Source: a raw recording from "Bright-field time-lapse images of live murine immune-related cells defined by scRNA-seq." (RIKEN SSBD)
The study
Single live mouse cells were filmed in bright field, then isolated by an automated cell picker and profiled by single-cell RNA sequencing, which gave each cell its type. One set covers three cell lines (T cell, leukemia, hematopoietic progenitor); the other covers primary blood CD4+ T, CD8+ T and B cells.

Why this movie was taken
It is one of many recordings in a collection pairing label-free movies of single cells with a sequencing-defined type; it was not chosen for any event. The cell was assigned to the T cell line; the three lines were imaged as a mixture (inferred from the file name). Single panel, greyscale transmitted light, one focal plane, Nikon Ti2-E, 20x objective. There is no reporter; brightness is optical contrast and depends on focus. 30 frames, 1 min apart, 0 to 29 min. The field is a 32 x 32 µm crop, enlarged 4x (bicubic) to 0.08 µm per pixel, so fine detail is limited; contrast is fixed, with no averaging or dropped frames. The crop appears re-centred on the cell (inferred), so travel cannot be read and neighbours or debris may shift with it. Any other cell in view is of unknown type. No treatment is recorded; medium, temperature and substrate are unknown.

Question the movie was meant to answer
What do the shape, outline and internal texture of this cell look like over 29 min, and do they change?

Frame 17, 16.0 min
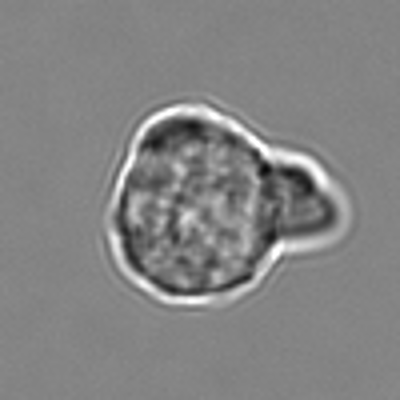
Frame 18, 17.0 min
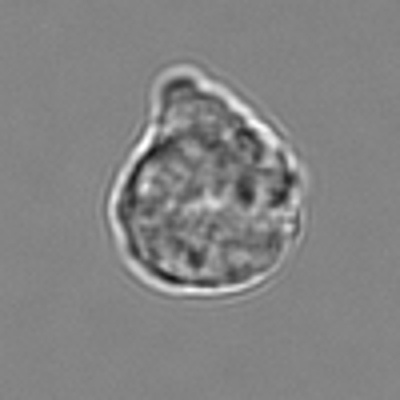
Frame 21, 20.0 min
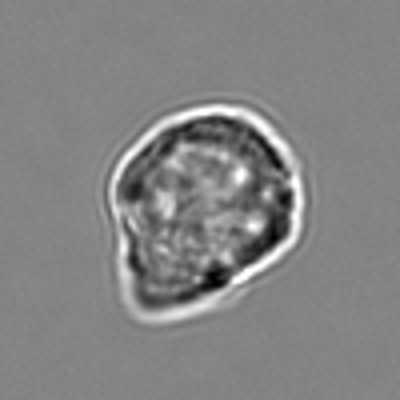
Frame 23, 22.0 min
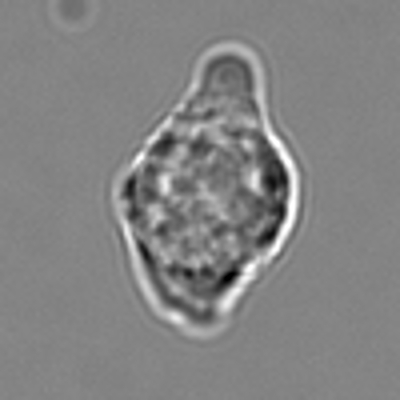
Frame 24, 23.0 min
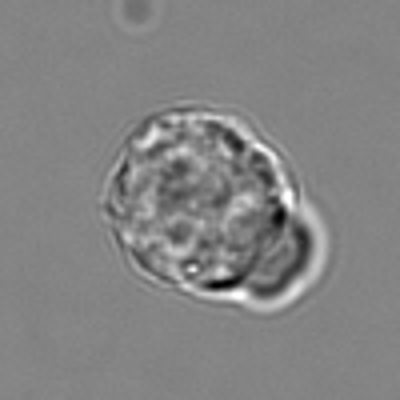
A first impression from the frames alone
The lobe may circle the cell in one rotational sense for more than a full turn, starting earlier than the notes say. The notes follow a shift from 19 to 25 min. Taking the main lobe from 15-16 min onward, its bearing by eye goes right side (16 min), top (17), lower left (19-20), bottom (21-22), lower right (23), upper right (24), top (25-28). Each large step, taken by the shorter arc, is counterclockwise as displayed, adding up to about one and a quarter turns. Circus movements, where a bleb travels because membrane tears from cortex ahead while cortex heals behind, are known in embryonic and other blebbing cells. Caution: only about five large jumps exist, and if each were random in direction all five would agree about 1 time in 16. The second lobe at 22 min breaks the single-lobe picture, and jumps before 15 min show no consistent sense.

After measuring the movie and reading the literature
Blebbing T cell: circling lobe not shown
In one blebbing mouse T-line cell the main lobe shows up at changing places on the edge that can be linked into just over one counterclockwise turn, but pictures taken once a minute cannot tell a lobe travelling around the cell from separate lobes opening one after another.

The test that would decide this, following one lobe between sites every second or two, cannot be run on frames one minute apart. What follows is about one cell and five relocations.

The cell is a rounded T-line cell that repeatedly pushes out a large lobe, 3-6 um beyond the body. The first reader said that from 15-16 min the lobe circles counterclockwise by about one and a quarter turns. Two measures of bearing agree with the eye bearings: right, top, lower left, bottom, lower right, upper right, top. Linked by shorter arcs, 5 of 5 large steps are counterclockwise, about 1.26 turns.

The link is fragile. At 22 min there are two lobes, and the taller is at the top (5.2 against 4.25 um). With that lobe in the series, two steps become clockwise and the same-sense run falls from six to three. That top lobe grew while the lower one persisted, so one lobe clearly opened on its own; it is not itself a link in the chain. At 18 min the lobe is nearly gone, and at 19 min a ragged patch is left at the top with a new lobe almost opposite, which looks like retraction in place. Lobes in view dwell for 2-4 frames at 0, about 12 and about 5 degrees per minute, below the 40 or so that circling would need, though what drift there is runs mostly counterclockwise.

Chance is not excluded: 6.4% of orders of these bearings are single-sense, and runs of five or more turn up in 25%, six or more in 11%, of random 12-event series. The window was chosen after seeing the movie. None of four other movies measured circles; pooled big steps are 9 counterclockwise, 8 clockwise, but only one of them has comparably large lobes.

Two further tests do not settle it. Rim halo is brighter ahead of the lobe at 15-17, 19-21 and 23 min, as circling predicts, but the sign reverses at 22 and 24-28 min, and it is also positive before 15 min. Texture registration works on imposed turns and in another T-line movie, but matches in only 7 of 29 pairs here; rolling is unsupported, not refuted.

The stretch from 22 to 25 min may be real sideways travel: a lobe at 330, 42, 87 degrees in order. It may also be more separate blebs. A flat view also hides lobes above and below the cell.

The record says nothing of blebs. Blebbing T cells are known, and travelling cortical waves are known in blastomeres. Verdict: ordinary blebbing with a suggestive order, about 60%; circling over a full turn about 5%; the mechanism is untested.

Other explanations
(1) Local sideways travel of one lobe at about 22-25 min amid independent blebs: about 25%. For: ordered bearings over 2-3 steps, crescent at 24 min. Against: the 22 min top lobe vanished within one interval, so lobes can be replaced as fast. Half-height width at 24 min (70 deg) is no wider than at 20, 21 or 23 min (60-80 deg), so the crescent is not distinct by that measure. (2) True circus movement over more than one turn, 15-28 min: about 5%. For: 5 of 5 linked steps; CCW-ahead rim halo brighter than CW-behind, as a healing trail predicts, at 15-17, 19-21 and 23 min. Against: that asymmetry reverses at 22 and 24-28 min (7 of 13 lobed frames positive), and is also positive at 3, 6, 7 and 9 min where steps have no consistent sense; two lobes at once; dwelling; gap at 18 min. (3) The body rolls and carries the lobe: about 6%. For: the 21 to 22 min texture match exceeds the null (r 0.43, -21 deg), and out-of-focus lobes (6, 27-28 min) show the geometry is three-dimensional. Against: for 22 to 25 min best rotations are -42, -30, -24, clockwise while the lobe goes CCW, but with r 0.28-0.34 below the 95% null 0.37. Texture matches above null in only 7 of 29 pairs (26 of 29 in other3), so rolling is not excluded. (4) Projection or processing artefact: about 4%. A flat, single-plane view of a rounded cell hides lobes above and below, so a lobe passing over the top would seem to jump to the other side; re-centring shifts position but cannot turn a lobe; enlargement and contrast cannot move one by tens of degrees; no repeated frames. The lobes are real; one-per-minute sampling could by itself create the apparent sense (aliasing), which is counted in the best explanation.

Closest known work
Nearest opened: PMC7028084 (opened by keyword): Arp3-depleted primary T cells bleb with transient balloon-like protrusions. Same kind of lobe, T lineage; differs in knockdown and in migrating cells; no passage on circling was returned. What is left as new against it: only the possible order of lobes around the rim, which is not established here. PMC8982894 (opened): periodic contraction waves travel around mouse embryo blastomeres with 80-150 s periods; travel around a rounded cell, but contraction waves in embryo cells. PMC5532237 (opened): bleb sites biased by local membrane geometry in Dictyostelium, a known way for new sites to be non-random. PMC9337749, PMC3989058, PMC4632591, PMC7817837, opened by keyword: 'circus' returned no passage. Circus movement in dissociated embryonic cells is established knowledge, not checked in a paper here: searches 17, 18, 24, 29, 34 found no open paper describing it, and PMC2064524 and PMC2242772 were unavailable.

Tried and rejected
Rim-halo side asymmetry and trough as a trace of healing cortex: positive early, negative late, and a lab-frame dimness at 150-270 deg runs through much of the movie, so not proof either way. Interior texture rotation: recovers imposed turns of 40 and 100 deg (39, 99) and follows other3, but the subject's texture changes too fast; the unnormalised first version was replaced. Automatic bearing at 0 min failed because the neighbour merges with the mask; an eye value of 300 deg was used. Frame-order permutation is weak because lobe-free frames add random winding. Not run: vacated-site against swept-arc halo test; blind bearing scoring by a second reader.

